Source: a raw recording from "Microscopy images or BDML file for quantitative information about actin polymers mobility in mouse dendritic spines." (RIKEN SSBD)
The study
The authors image cultured mouse hippocampal neurons before and after glutamate uncaging, a protocol for inducing structural long-term potentiation of dendritic spines, and ask how actin filaments affect the movement of large molecules inside spines. Other movies use soluble fills, or CaMKIIalpha or cofilin constructs; some neurons carry ADF/cofilin shRNA.

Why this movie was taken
It is one short example series, of a neuron (12-15 days in vitro) with control shRNA; companion series show a Tiam1QK deletion construct and ADF/cofilin shRNA. Left: Tiam1QK-EGFP, a mutant of the Rac1 exchange factor Tiam1. Middle: mCherry cell fill. Right: merge, EGFP green, mCherry magenta. Channel identity is inferred. Each of the 6 frames is a maximum projection (inferred), so depth is lost. Panels are 17.7 µm wide, 0.046 µm per pixel. Uncaging is at time 0; the target spine is not marked. Listed times are only -10, +1, +15 and +30 min, so exact frame times are unknown and spacing is uneven; frames 1-3 are inferred to precede uncaging and frame 4 to be at about +1 min. Contrast is fixed per channel, gamma 0.7, lightly smoothed, without bleach correction; the brightest areas may be saturated. Black edge strips are probably drift-correction padding.

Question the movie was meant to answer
Do spine shape and the distribution of Tiam1QK-EGFP, relative to the mCherry fill, differ before and after glutamate uncaging, and if so where?

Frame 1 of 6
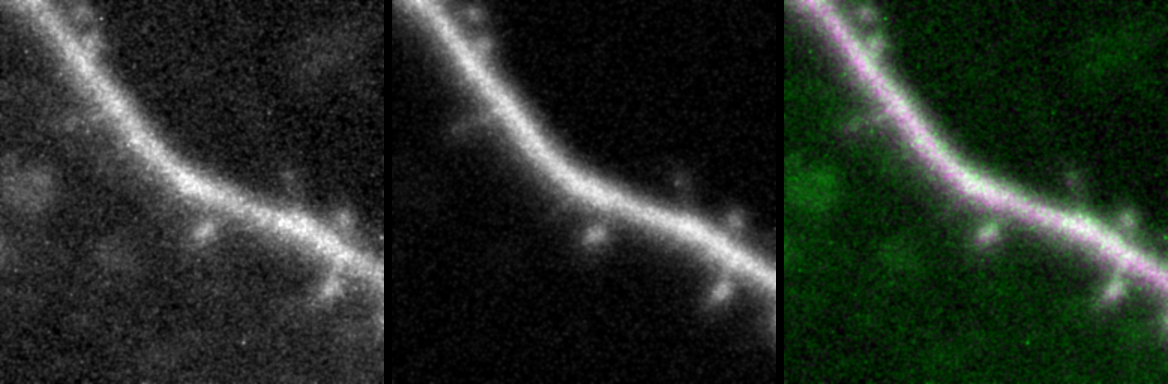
This dendrite carries spines, small protrusions that usually receive excitatory synapses and are shaped by an actin network that continually turns over. Known from other work, uncaged glutamate opens NMDA receptors, and the resulting calcium activates CaMKII. Rac1 exchange factors such as Tiam1 then promote actin assembly, while ADF/cofilin severs and remodels filaments, so the spine head enlarges within minutes. Dense actin may also hinder large proteins from leaving. Because this neuron carries control shRNA, its ADF/cofilin should be intact. Tiam1QK probably has impaired exchange activity, which would make it more a tracer of Tiam1 localisation than a driver of growth. The mCherry fill reports accessible volume, so the test is whether Tiam1QK-EGFP gains in a spine beyond what volume alone explains.

The dendrite is at its inferred pre-uncaging baseline. A few spines flank a smooth, continuous shaft: a distinct head sits below the bend, others lie toward both ends, and thinner, dimmer protrusions lie between. Tiam1QK-EGFP fills the shaft and the clearer spines along with mCherry. Its ratio to mCherry is about a quarter higher in the two clearest heads than in the shaft, equally in both, so there may be mild resting retention, though display scaling could contribute. Its opposite-edge offset from mCherry along the shaft, about 0.1 µm and the same for spines, probably reflects channel misregistration rather than membrane binding. Hazy EGFP-channel patches lacking mCherry probably lie outside this neuron.

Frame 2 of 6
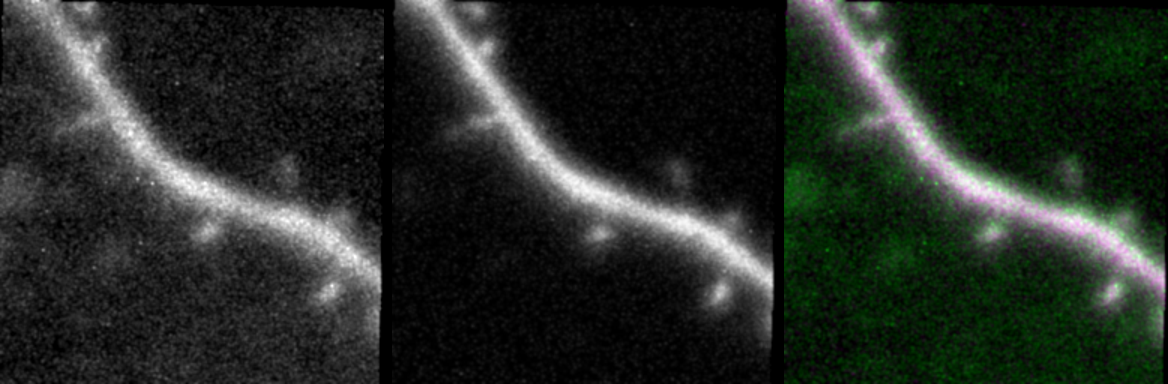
The thin protrusions are changing before the inferred uncaging, so this dendrite's baseline is not static. On the upper stretch of shaft, a filopodium-like protrusion is now brighter and can be followed from the shaft to a faint tip. Beyond the bend, a dim spine on the opposite side has gone from a small speck to a rounder, broader head. The established head below the bend stays about the same size, and the one toward the lower end looks more compact.

Tiam1QK-EGFP rises along with mCherry in the two thin protrusions, so more visible volume explains the gain without any selective recruitment. Young hippocampal neurons are known to show spontaneous actin-driven protrusion motility, which probably contributes here. A shift in focus or dendrite tilt could also bring these structures into better view. Growth after uncaging will therefore have to exceed these changes and persist in one spine.

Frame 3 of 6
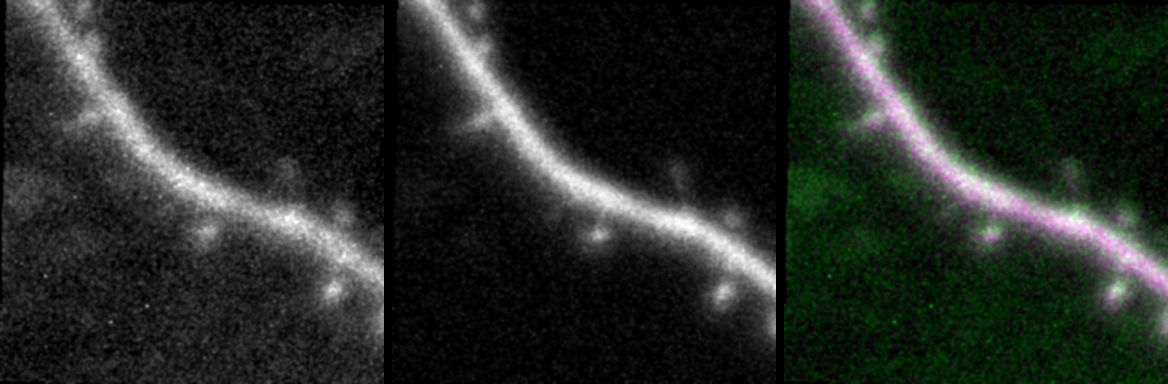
The thin protrusions remain labile before the inferred uncaging, and some of the last interval's changes have now reversed. The filopodium-like protrusion on the upper shaft is slightly shorter and stubbier: its faint outermost part is gone while its base stays bright, which fits partial retraction. Probably its actin core shortened as disassembly or rearward flow outpaced tip assembly, although a tilt out of focus could also hide the tip. The dim spine beyond the bend has a narrower head, about a quarter dimmer in the mCherry fill, so its earlier broadening was not lasting growth. Nearer the lower end, a small spine close to the shaft now shows a more distinct head.

The two clearest spines, below the bend and toward the lower end, keep roughly their size. Tiam1QK-EGFP still follows mCherry in them, with no gain over the slight excess they already had relative to the shaft. These steadier heads are therefore the better baseline for judging growth after uncaging.

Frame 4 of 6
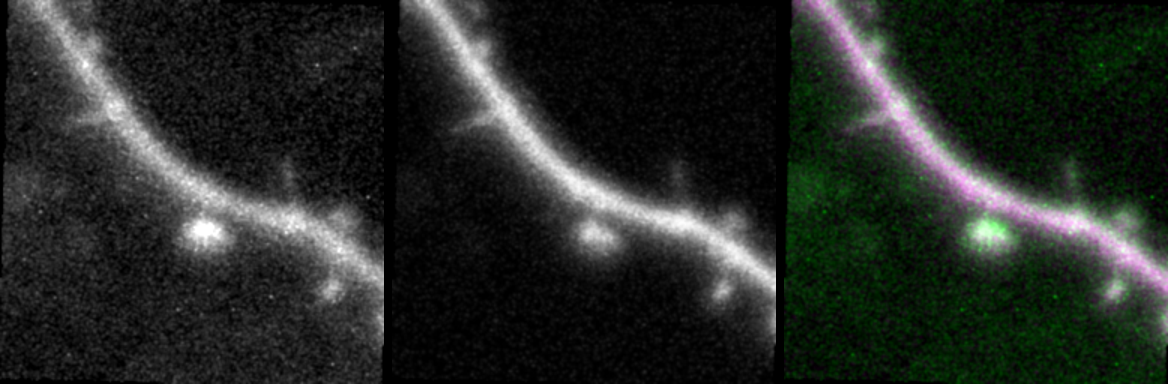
The spine below the bend is responding as expected of a glutamate-stimulated spine: its head swells and gathers Tiam1QK-EGFP by the inferred +1 min. The mCherry fill shows a broader, brighter head with about three times its earlier total signal, a change well beyond the baseline fluctuations, so this is probably the uncaging target.

Tiam1QK-EGFP rises more than volume explains, about fourfold: the head now outshines the shaft in EGFP, whereas in mCherry it remains dimmer. Relative to the shaft, the head's EGFP-to-mCherry ratio is up by about a quarter to a third, a lower bound because the EGFP display saturates there. Known from other work, CaMKII forms a complex with Tiam1 during structural LTP (PMC12658306), so new binding sites probably retain it; hindered exit through the actin network could also contribute. If Tiam1QK is exchange-deficient, this accumulation would not need its own exchange activity, and endogenous exchange factors could drive growth.

The spine toward the lower end does not enlarge or enrich, so the response is local. The thin protrusions still change shape, with the one beyond the bend now narrow and filopodium-like.

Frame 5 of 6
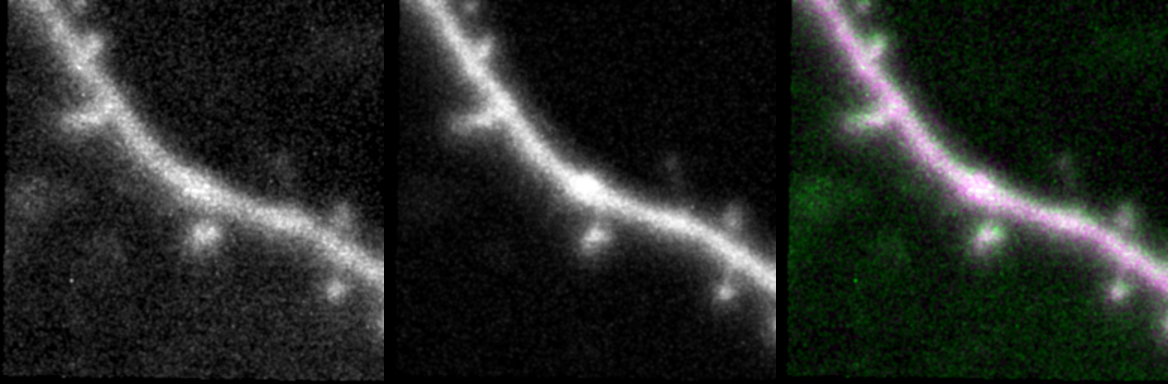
The stimulated spine loses its extra Tiam1QK-EGFP but keeps part of its growth, so by what is probably +15 min accumulation and enlargement have separated. The mCherry head narrows and its total signal falls by about 40%, yet it remains roughly 1.6 to 1.9 times its pre-uncaging level. Tiam1QK-EGFP falls further, by about half, so its ratio to mCherry is back at baseline and the head no longer outshines the shaft. Since the shaft keeps its EGFP and the spine toward the lower end loses only about a tenth, bleaching alone cannot explain this. In hippocampal slices too, a large early swelling relaxes to a smaller sustained one (PMC7000694). Probably the binding sites or actin network that retained Tiam1QK weakened, letting it diffuse out. The remaining EGFP-rich rim lies on the same side as the channel offset, so it is no evidence for residual enrichment.

The shaft beside this spine now has a local bulge, with mCherry up by about a third and a smaller EGFP rise, which suggests added volume there; local swelling, an overlapping protrusion or an mCherry-rich organelle could explain it. The filopodium-like protrusion on the upper shaft thickens, with both signals nearly doubling, while the one beyond the bend fades, so spontaneous remodelling continues.

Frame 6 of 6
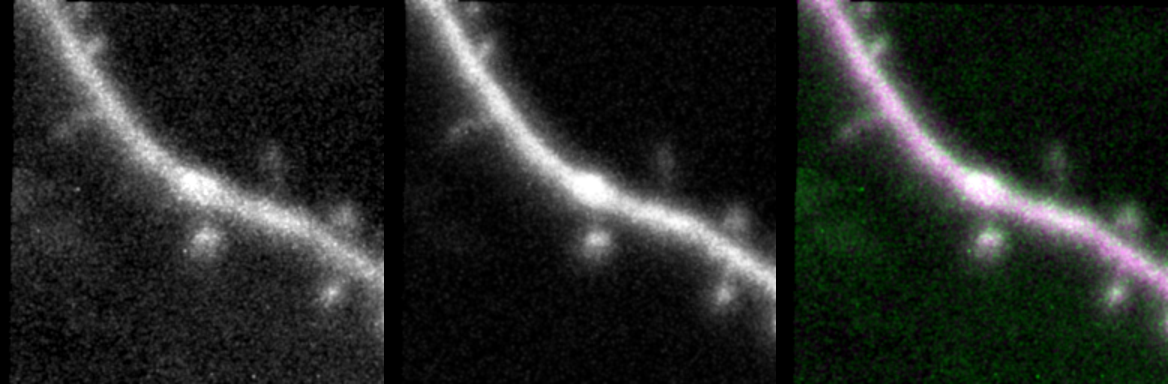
The stimulated spine settles into a rounded head that is still larger than before uncaging, without regathering Tiam1QK-EGFP, by what is probably +30 min. Its mCherry signal declines only slightly further and remains roughly 1.4 to 1.7 times its pre-uncaging level, while the unstimulated spine toward the lower end stays at its own baseline. Tiam1QK-EGFP keeps to its baseline ratio with mCherry and stays dimmer than the nearby shaft. Most of the early Tiam1QK pool has therefore probably exchanged back into the dendrite, and the lasting enlargement does not need that retention to continue.

The bulge in the neighbouring shaft persists and broadens, and its Tiam1QK-EGFP rises further; mCherry saturates there, so its gain cannot be judged. The shaft just beyond it also brightens, so part of the rise is not specific to the bulge. Swelling after strong local stimulation is one possibility, but a spine or organelle overlapping the shaft in projection is another.

The filopodium-like protrusion on the upper shaft loses most of its thickness and signal, while the dim one beyond the bend brightens and extends again. The spine toward the lower end changes shape without clear enlargement. Unstimulated protrusions thus stay labile, while clear stimulus-related Tiam1QK enrichment was confined to one spine, early after the inferred uncaging.

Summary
Dendritic spines couple synaptic calcium to actin remodelling. Known from other work, calcium activates CaMKII, Rac1 exchange factors such as Tiam1 promote actin assembly, and ADF/cofilin severs and remodels filaments, so the head enlarges.

Before the inferred uncaging (frames 1-3), thin protrusions lengthened and retracted spontaneously, while the spine below the bend roughly kept its size and Tiam1QK-EGFP followed mCherry, with at most a slight resting excess in spine heads. At about +1 min (frame 4), this spine, probably the target, swelled to about three times its mCherry signal and gathered Tiam1QK-EGFP until its head outshone the shaft. Calcium-driven binding, perhaps to CaMKII, or hindered exit through actin probably retained it. By probably +15 min (frame 5) the head had partly shrunk and the extra Tiam1QK-EGFP was gone. At probably +30 min (frame 6) it was round, still larger than at baseline, and not enriched again. A bulge appeared in the adjacent shaft in frame 5 and broadened in frame 6. The spine toward the lower end showed no comparable swelling or enrichment, so the strong response was local.

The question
Yes, both differ, in one spine: shape throughout the frames after uncaging, Tiam1QK-EGFP distribution only early. Compared with frames 1-3, the spine below the bend in frame 4 has about 3 times the mCherry signal and about 4 times the Tiam1QK-EGFP, so its ratio relative to the shaft rises by about a quarter to a third, or more given EGFP saturation; added volume alone does not explain the gain. In frames 5 and 6 this ratio is back at baseline, while the head keeps roughly 1.6-1.9 and then 1.4-1.7 times its baseline mCherry signal. This resembles the transient and sustained phases of structural LTP in slices (PMC7000694). Exact sizes are uncertain because heads are near the resolution limit and depth is lost. Other spines show no clear enrichment. The target, exact times and channel identity are inferred, and one dendrite without a sham-uncaged control cannot establish cause or a general effect.

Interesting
1. The shaft beside the stimulated spine bulges as that spine shrinks, at first more in mCherry than in Tiam1QK-EGFP. This could be local swelling, an mCherry-rich organelle or a spine overlapping in projection. Companion neurons show mCherry-rich shaft swellings already in their first frames, so stimulation need not be the cause. I am confident that the bulge appears, but not of its cause. Z-stacks with membrane and organelle markers, plus sham uncaging, would help.

2. The stimulated spine stays enlarged in mCherry after Tiam1QK-EGFP enrichment ends, so retention may end independently of head size. I am moderately sure, given saturation and a single spine. In the companion example lacking the PHn-CC-Ex region, a swollen spine also enriches early (about a third above its baseline ratio) and loses it, so this one pair gives no sign that the region is needed for early gathering. Known from other work, a CaMKII-Tiam1 complex is proposed to sustain Rac1 activity (PMC12658306); loss of detectable enrichment here does not exclude a small retained pool. Photoactivating Tiam1QK at successive times, with wild-type and CaMKII-binding mutants, would measure its release.

3. Thin protrusions remodel throughout, whereas the spine toward the lower end is steadier in size. They may lack stable synapses or actin anchoring. The lability is fairly clear, though focus contributes and its cause is unknown. Faster volumetric imaging with PSD-95 and actin markers could test this.

